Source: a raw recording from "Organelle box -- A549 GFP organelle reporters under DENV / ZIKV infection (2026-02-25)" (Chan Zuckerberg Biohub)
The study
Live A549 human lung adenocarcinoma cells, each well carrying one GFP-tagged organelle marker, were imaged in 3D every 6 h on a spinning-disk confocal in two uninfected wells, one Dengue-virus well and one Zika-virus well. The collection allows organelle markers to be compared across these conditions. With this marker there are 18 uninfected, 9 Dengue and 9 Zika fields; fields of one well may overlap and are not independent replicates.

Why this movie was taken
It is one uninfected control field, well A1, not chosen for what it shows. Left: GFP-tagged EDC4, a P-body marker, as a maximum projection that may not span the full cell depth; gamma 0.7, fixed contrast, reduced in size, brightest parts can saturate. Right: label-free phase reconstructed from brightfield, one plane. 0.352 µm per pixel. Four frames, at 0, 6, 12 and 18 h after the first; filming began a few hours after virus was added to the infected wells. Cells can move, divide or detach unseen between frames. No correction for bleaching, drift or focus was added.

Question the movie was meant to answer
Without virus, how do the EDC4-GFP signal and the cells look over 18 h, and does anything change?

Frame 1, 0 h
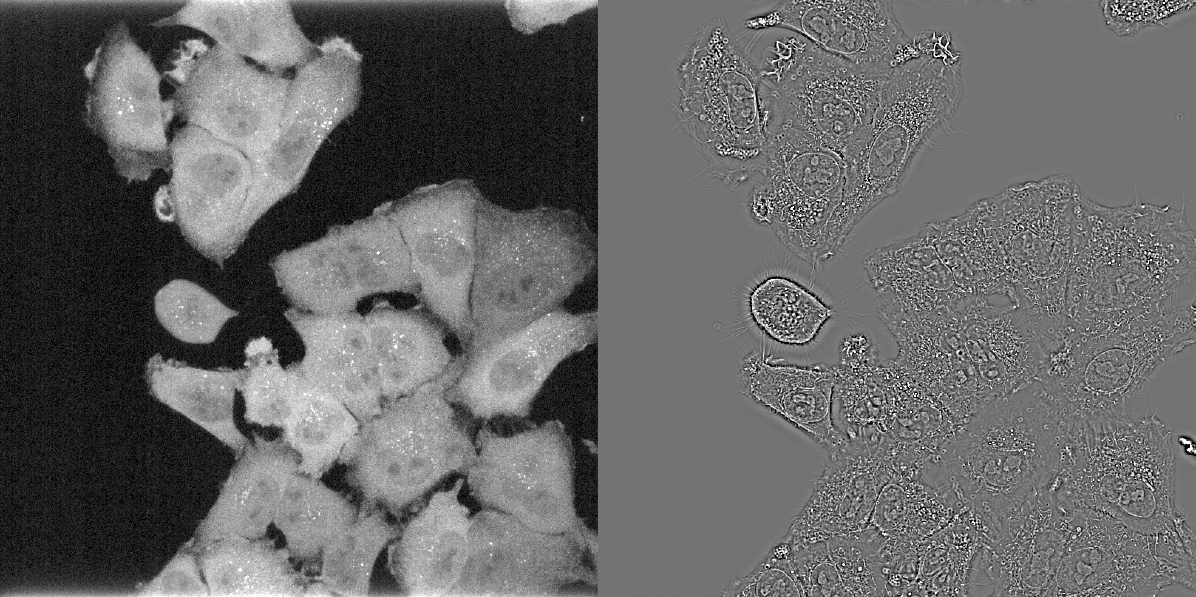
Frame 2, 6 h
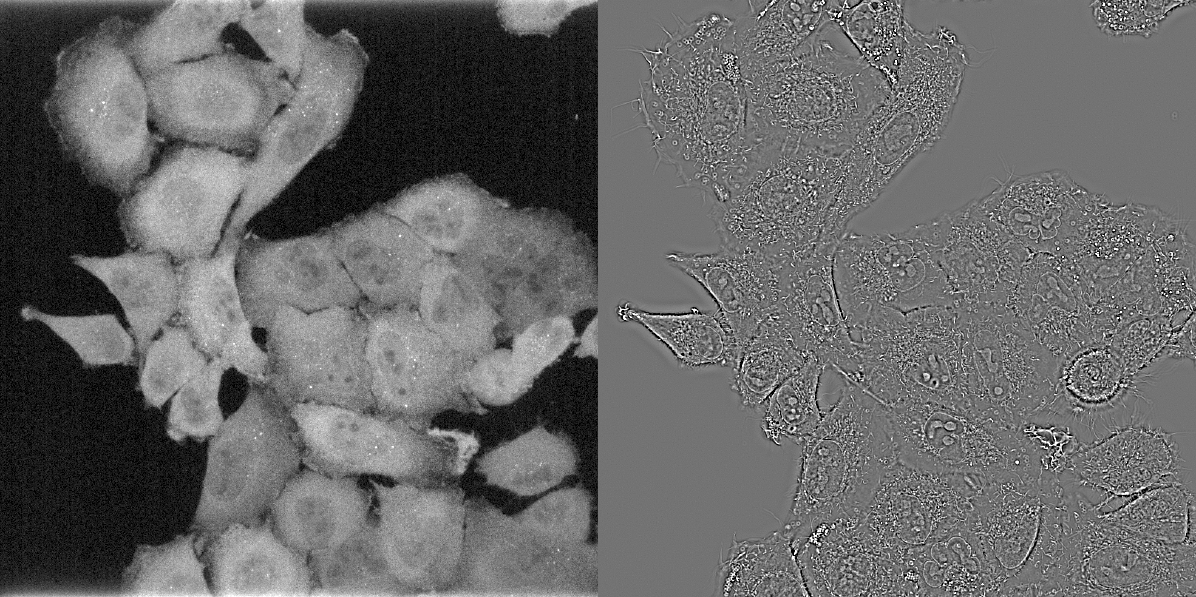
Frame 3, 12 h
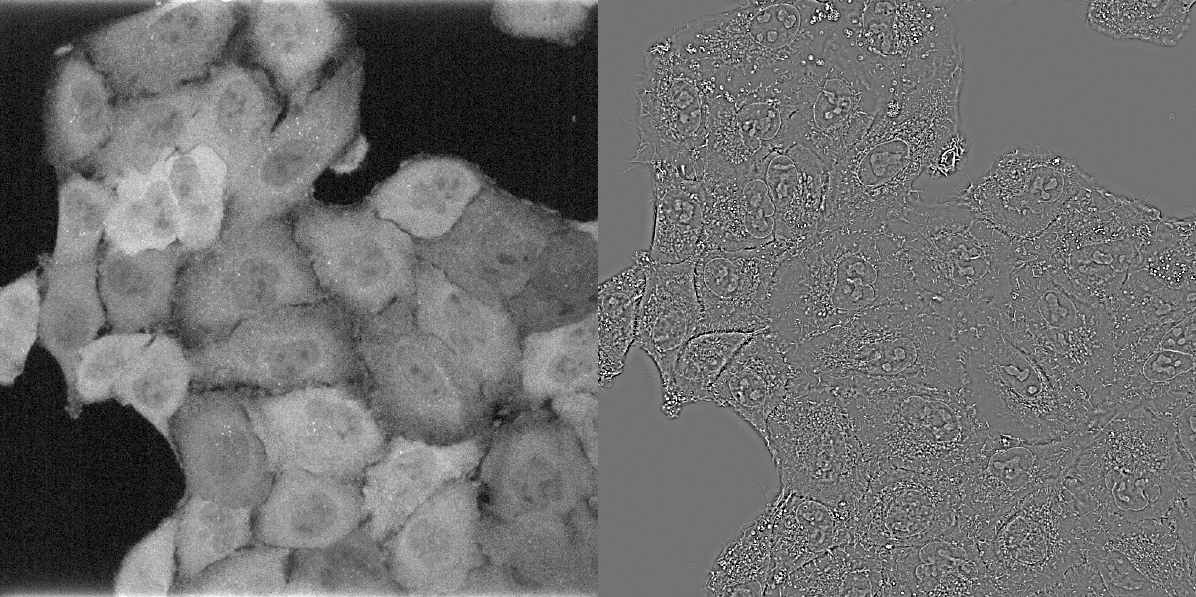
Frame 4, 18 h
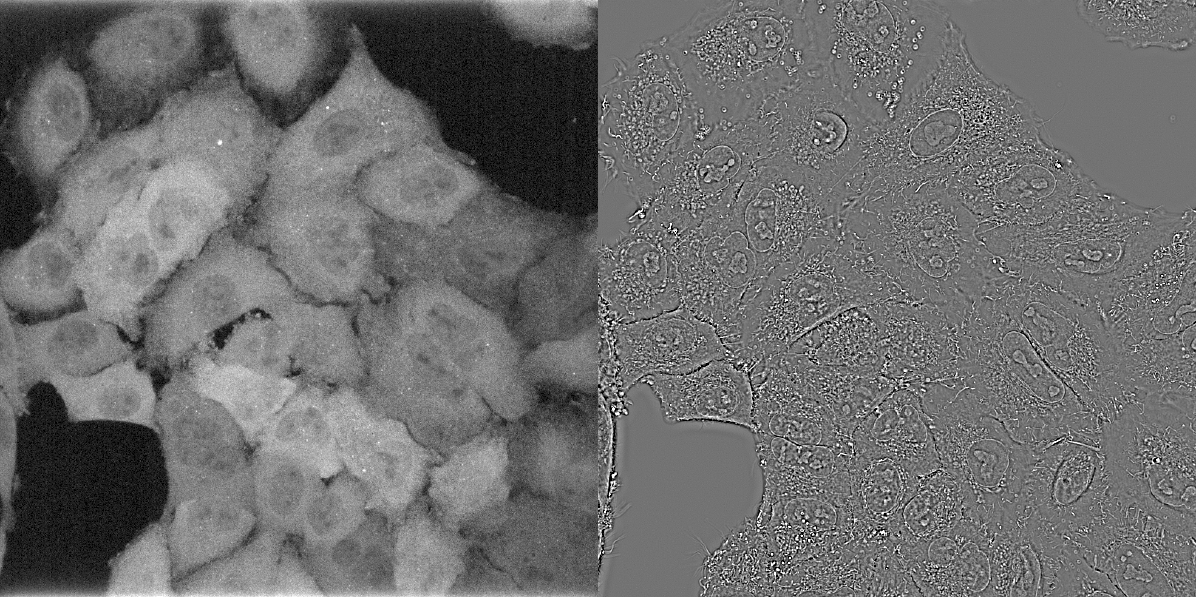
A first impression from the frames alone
P-body load falls as the sheet closes, while dispersed EDC4 is largely kept. Clear EDC4 puncta are common at 0 h, much sparser at 6 h, fewer again at 12 h and little changed at 18 h. The earlier notes put the dimming of dispersed signal at only about a quarter over 18 h. The loss runs alongside gap closure, fading edge ruffles and growing contact, so P-bodies may be reporting the mRNA or translation state of cells leaving a sparse or handling-stressed state. P-bodies are known to grow when non-translating mRNA is plentiful. The link to crowding is inference: time after handling, medium use, repeated light and focal depth change in parallel.

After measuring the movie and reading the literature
Early P-body dots fade without added crowding
In all four uninfected fields opened, the bright EDC4 dots in lung cancer cells became about two to three times rarer within six hours even where crowding was unchanged, and fading of the dots under the microscope light could account for much or nearly all of it, with settling after handling the main biological alternative.

P-bodies are cytoplasmic granules of untranslated mRNA and decay proteins. The first reader saw EDC4 puncta dwindle as the cell sheet closed and linked this to crowding or to recovery from handling.

What could not be tested comes first. There is no unilluminated well, full-depth stack, second marker or measure of translation, so a real loss of P-bodies cannot be separated from bleaching of their GFP. The bleaching test partly went against biology: the only unsaturated extracellular speck faded to 0.76, 0.53 and 0.47 in the same measure used for spots, and dimming the 0 h spots to 0.5 reproduces the 18 h counts in the main field and A1_1.

The early fall itself is visible and repeats. Main-field spots per 1000 µm² went 8.3, 2.6, 1.7, 1.1, while 75% of dispersed GFP remained. From 6 h on, spots are scarcely above equal-sized dark dips, so the later course in this field is not resolved. The 0 to 6 h drop was found in 4 of 4 uninfected fields from two wells, in one Dengue field and weakly in one Zika field, which later rises.

Rising crowding is not required. Compared at equal local coverage within each field, spots fell in 4 of 4 uninfected fields: 8.0 to 2.7, 10.0 to 3.5, 7.4 to 2.1, 10.6 to 5.1. A1_1 did not become more covered at all. Crowding may contribute a little: at 0 h denser regions had fewer spots when pooled (x0.61 per 0.2 coverage), but not in B1_4 or DENV_1, not significantly later, and regions away from a free edge had more spots, not fewer. Tiles come from few wells, so intervals are optimistic.

A real component is possible. At 6 h, dimming by the speck's 0.76 leaves more spots than seen in 5 of 5 fields simulated, narrowly in two, and A1_1's dispersed GFP stayed level to 12 h. Against that, the speck's raw peak fell to 0.55 by 6 h, which would be enough. The maximum projection may omit depth, and cell edges soften by 18 h, so focus could add to the late loss; it does not explain the 6 h fall in B1_0.

The biology proposed is largely in print. PMC11268890 reports fewer P-bodies at high density and induction by serum in HCT116 and NIH3T3, and says A549 keeps YAP nuclear despite contact. PMC3534667 shows dispersal in mitosis. What remains is a live A549 example of uncertain cause.

Practical lesson: compare infected wells with uninfected wells at the same time, not with their own first frame.

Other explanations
1. BLEACHING/DETECTION (nearly sole cause, with focus, ~45%). For: speck fading matches 12-18 h counts in main and A1_1; its raw peak at 6 h (0.55) would even over-explain the 6 h counts; dim spots are poorly detected. Against: DoG fading of 0.76 leaves too many spots at 6 h in 5 of 5 fields, two narrowly; A1_1 dispersed GFP unchanged to 12 h; ZIKV_3 lost few spots by 6 h under the same frame spacing. Rests on one unsaturated speck, whose fluorophore may differ from GFP.
2. REAL DECLINE AFTER HANDLING/SERUM (substantial share ~45%). For: excess loss at 6 h; serum induces P-bodies within 1 h in HCT116 and NIH3T3 (PMC11268890). Against: no timing of medium or serum known; bleaching suffices later.
3. CROWDING (main driver <10%; minor contributor ~35%). For: pooled 0 h density x0.61 (0.48-0.73) per 0.2 coverage; sparsest bins richest in 4 of 6 fields at 0 h. Against: not so in B1_4 and DENV_1; not significant at 6, 12 or 18 h; fall persists at matched coverage in 4 of 4 uninfected fields; regions farther from a free edge had MORE spots at 0 h (x1.31, 1.10-1.77). A549 is stated to keep YAP nuclear despite contact.
4. FOCUS/DEPTH (contributor ~20%). For: blur of sigma 1.2-1.6 px abolishes spots; edges soften by 18 h in all fields. Against: 6 h fall in B1_0 without edge softening (0.119, 0.120); A1_1 edges sharp at 12 h (0.126) with few spots; flat phase ratio. A lost z-range cannot be excluded.
5. CELL DIVISION (contributor ~15%). P-bodies disperse in mitosis (PMC3534667). The main island cell appeared undivided and still lost spots.
6. PURE NOISE at 0 to 6 h (<3%).

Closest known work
NEAREST: PMC11268890 (opened; figures not viewed), eLife 2024, YAP/TAZ enhances P-body formation. Same: fewer P-bodies at high density; rapid induction by serum. Differs: fixed DDX6/DCP1A or LSM14A staining, density and serum tests in HCT116 and NIH3T3 rather than A549, no live time course; states that YAP stays nuclear regardless of contact in A549.
PMC3534667 (opened): U2OS P-bodies disperse in mitosis; about 4 per cell in G1 and G1/S, 7 in S/G2; GFP-Dcp1a recovers in seconds with ~32% immobile. Same: live change in P-body number. Differs: cell-cycle cause, another protein.
Opened by keyword only: PMC11169490 (confluency and AGO2; passages show no P-body counts), PMC9987799 (EDC4 interactions), PMC13615683 (DYRK1B maintains P-body number); no density or time series in the passages read.
LEFT AS NEW: only a live A549 EDC4 time series whose early fall does not need rising coverage, and that is not separated from bleaching.

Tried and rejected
Wider spot detector (sigma 1.5/4) and 'punctate excess': swamped by cell-edge and nuclear texture, giving negative net counts even in visible cases. Puncta FWHM as focus test: later top peaks are single-pixel noise. Whole-image dimming: also scaled noise; replaced by spot-only dimming, which does not redraw noise. Thresholded speck sums: replaced by apertures and DoG. Automatic search for more specks: mostly picked cell edges, so no further bleaching standards. Within-frame free-edge terciles: no consistent pattern. ZIKV_3 late bright structures: identity unknown, not called P-bodies.

